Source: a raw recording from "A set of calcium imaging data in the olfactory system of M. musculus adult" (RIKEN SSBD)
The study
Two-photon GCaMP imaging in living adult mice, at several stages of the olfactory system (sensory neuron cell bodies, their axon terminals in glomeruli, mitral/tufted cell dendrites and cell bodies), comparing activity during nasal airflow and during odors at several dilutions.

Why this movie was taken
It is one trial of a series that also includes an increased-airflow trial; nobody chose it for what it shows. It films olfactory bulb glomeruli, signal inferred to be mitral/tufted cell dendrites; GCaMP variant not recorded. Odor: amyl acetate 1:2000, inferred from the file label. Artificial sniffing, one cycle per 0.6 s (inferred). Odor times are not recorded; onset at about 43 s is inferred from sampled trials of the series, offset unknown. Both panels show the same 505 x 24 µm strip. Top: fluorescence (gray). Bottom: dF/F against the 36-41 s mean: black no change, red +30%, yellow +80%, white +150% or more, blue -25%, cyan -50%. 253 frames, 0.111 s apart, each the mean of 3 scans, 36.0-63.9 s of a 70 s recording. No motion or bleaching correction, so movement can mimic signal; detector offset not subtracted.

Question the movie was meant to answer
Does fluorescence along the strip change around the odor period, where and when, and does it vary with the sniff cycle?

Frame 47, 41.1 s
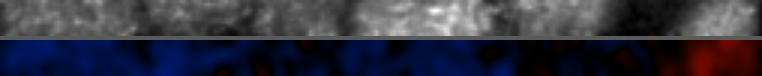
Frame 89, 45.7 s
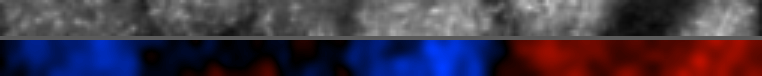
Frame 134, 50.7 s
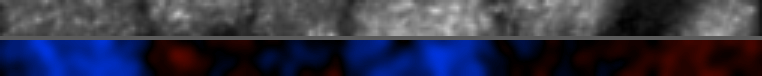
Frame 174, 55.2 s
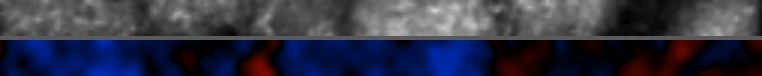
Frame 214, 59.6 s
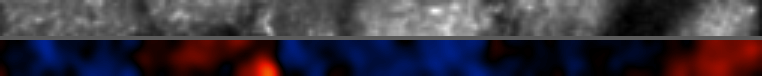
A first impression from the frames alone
Sustained suppression of airflow-driven tufts, nearly flat in one glomerulus and still rhythmic in the other, outlasting the brief excitation of the fifth. Seen: brightest-glomerulus tufts lose calcium from about 44.1 s, stay roughly 12% below their mean with only a small ripple, and return within a few frames near 56.8 s with full-sized cycles and no large rebound; the kymograph shows both edges as sharp steps. The end glomerulus falls over the same window but keeps clear pulses. The fifth is excited only to about 47.7 s. Established: amyl acetate can excite some glomeruli, while lateral or presynaptic inhibition suppresses others. Inference: the continuing excitation of this fifth glomerulus is not what holds the suppression for 12 s. Suppression could come from odor reducing mechanosensitive airflow drive in the receptor axons, from active glomeruli outside the strip, or from tonic interneuron inhibition. The different loss of rhythm in two equally lowered glomeruli suggests that mean level and sniff modulation are controlled separately.

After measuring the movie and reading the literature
Odor quiets two airflow-driven glomeruli, one losing more rhythm
In one trial, while an odor was present, two clusters of mouse smell circuitry that pulse with each artificial sniff both dimmed by about 15% for 12 seconds, but one kept about two thirds of its pulse and the other only about one third.

What is missing comes first: there is one odor trial in one mouse, and no repeat, flow trace or receptor imaging. Cause and cellular site are therefore untested.

Before odor, the left-end glomerulus G1 and the brightest, G4, pulse at the artificial sniff rate of 1.66 Hz. In the airflow trial both brighten and pulse more strongly, so airflow drives them.

When odor arrives, G5 is excited from 44.2 s, reaching +125%, and is near baseline by 48 s. In the same sniff G4 misses its pulse. It stays at -16% and returns within about 0.3 s near 56.8 s to full cycles without a rebound. G1 falls over the same window by 13-19%, depending on how its drift is treated. The drop covers 98% of pixels in both, without image shift, and is absent from the airflow trial. Two of six glomeruli show it. The observation is confirmed, with a larger drop than the reader's 12%.

The rhythms differ. G4 keeps 0.36 of its sniff amplitude (0.32-0.39), G1 0.69 (0.64-0.75); both halves of each agree, and frame averaging weakens all rhythms by the same 5.5%. In the airflow trial mean and rhythm fall together. Against that relation G4 loses 2.7 points of amplitude too many, G1 only 0.6. Against this reading, the baselines of the movies differ, and under one gain correction and a two-period fit the G4 excess is no longer distinguishable from zero; and G1, too, lies slightly below its line. Different scalar gains on different tonic shares, or indicator nonlinearity, could also contribute. 'Mean and modulation are controlled separately' remains a hypothesis.

The reader's other inference, that G5 does not hold the suppression, is only weakly supported. The dark gap beside G5 stays brighter until about 56.0-56.4 s, and G5 keeps a residual of similar absolute size. Some excitation thus lasts as long as the suppression, and tuft calcium reveals neither receptor input nor interneurons.

The best explanation is ordinary odor-evoked suppression of airflow-driven tufts. A fall in airflow alone fits poorly, because G2 does not fall and G6 does not rise, but it is not excluded. Nearest in print, PMC8059884 found MT calcium suppression mostly accompanied by glutamate suppression, and sniff coupling that depends on glomerulus and odor. PMC11908152 describes exclusively suppressed MT glomeruli. The presumed source paper could not be opened, though the file name implies that it plots this trial. What is left as new is the unequal rhythm loss in two suppressed glomeruli: a new case of a known kind, needing repeat trials, a nostril flow trace and receptor-terminal imaging.

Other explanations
1) Airflow falls when odor is switched in. For: both suppressed glomeruli are airflow-driven, and both drop with less rhythm after the airflow step. Against: G4 loses more rhythm than the airflow relation predicts, G2 rises with airflow and does not fall in odor (+2), G6 falls with airflow and does not rise in odor (-6). About 10% as sole cause; no flow trace, so not excluded.
2) Motion, focus or bleaching. Against: negligible shift, reversible sharp steps, neighbours unchanged or opposite. About 2%; a focus change in one plane cannot be excluded. G1 and other regions do drift.
3) One scalar gain per glomerulus on airflow drive, with different tonic shares. Gains of 0.36 and 0.69 would fit without separate control of mean and rhythm. Open.
4) GCaMP nonlinearity or a floor. Against: G4 at -15% in the airflow trial still pulses at 6.7%, and its troughs move too. Weakened because after gain correction that point lies only at about -6 to -11% (0% at gain 0.703) on the odor movie's scale. Open.
5) Out-of-phase excitation cancelling the rhythm. Against: the mean falls and phase moves only about 20 degrees.
6) G5 holds the suppression. Its tuft calcium is nearly back after 48 s, but a weak residual in G5 and the gap lasts to odor end, and tuft calcium does not report receptor input or interneurons. Not excluded.

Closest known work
Nearest: PMC8059884 (opened). MT tuft calcium with glutamate imaging: odor-suppressive calcium responses in 1.8% of glomerulus-odor pairs in anesthetized and 21% in awake mice, usually with glutamate suppression; inhalation coupling differs between glomeruli for one odor and falls with concentration, notably for esters. Same: suppressed tufts, glomerulus-specific loss of sniff coupling. Differs, and what is left as new: coupling loss was measured there in responsive glomeruli, here in two suppressed, airflow-driven ones, with unequal loss at similar mean drop.
PMC11908152 (opened): awake MT glomeruli including exclusively suppressed ones, suppression scaling with excitation; no separation of sniff amplitude and mean in the passages read.
PMC3027679 (opened): rat M/T units with airflow-driven rhythm without odor; electrophysiology.
PMC13116878 (opened): basal glomerular activity partly airflow-driven; no odor suppression of it in the passages read.
PMC7335155 (opened): mentions inhibitory OSN odor responses; main result is mixture antagonism.
PMC3610170 (opened): sniff-locked MTC activity; no matching result seen.
Inagaki et al. 2020 Cell Rep, widespread OSN inhibition: citation seen, not opened; a lead for receptor-level suppression.

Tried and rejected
Motion and repeated-frame checks explain nothing (a check failed on an indexing error and was redone). Phase cancellation rejected. Right-end glomerulus as 'end glomerulus' rejected. Pure airflow drop judged poor as sole cause. My earlier statement that G1 stays on its airflow relation was narrowed: it too falls slightly below. Processing: each frame averages 3 scans, which weakens a 1.66 Hz rhythm by 5.5% in every glomerulus alike; smoothing and gamma are fixed over time, and 8-bit video limits precision. None makes a reversible step or different ratios in two glomeruli. An unsubtracted detector offset scales mean and rhythm of one glomerulus equally, so ratios survive but absolute dF/F does not. The excerpt ends at 63.9 s, so later recovery is unseen. A check returned nothing (no searches left).

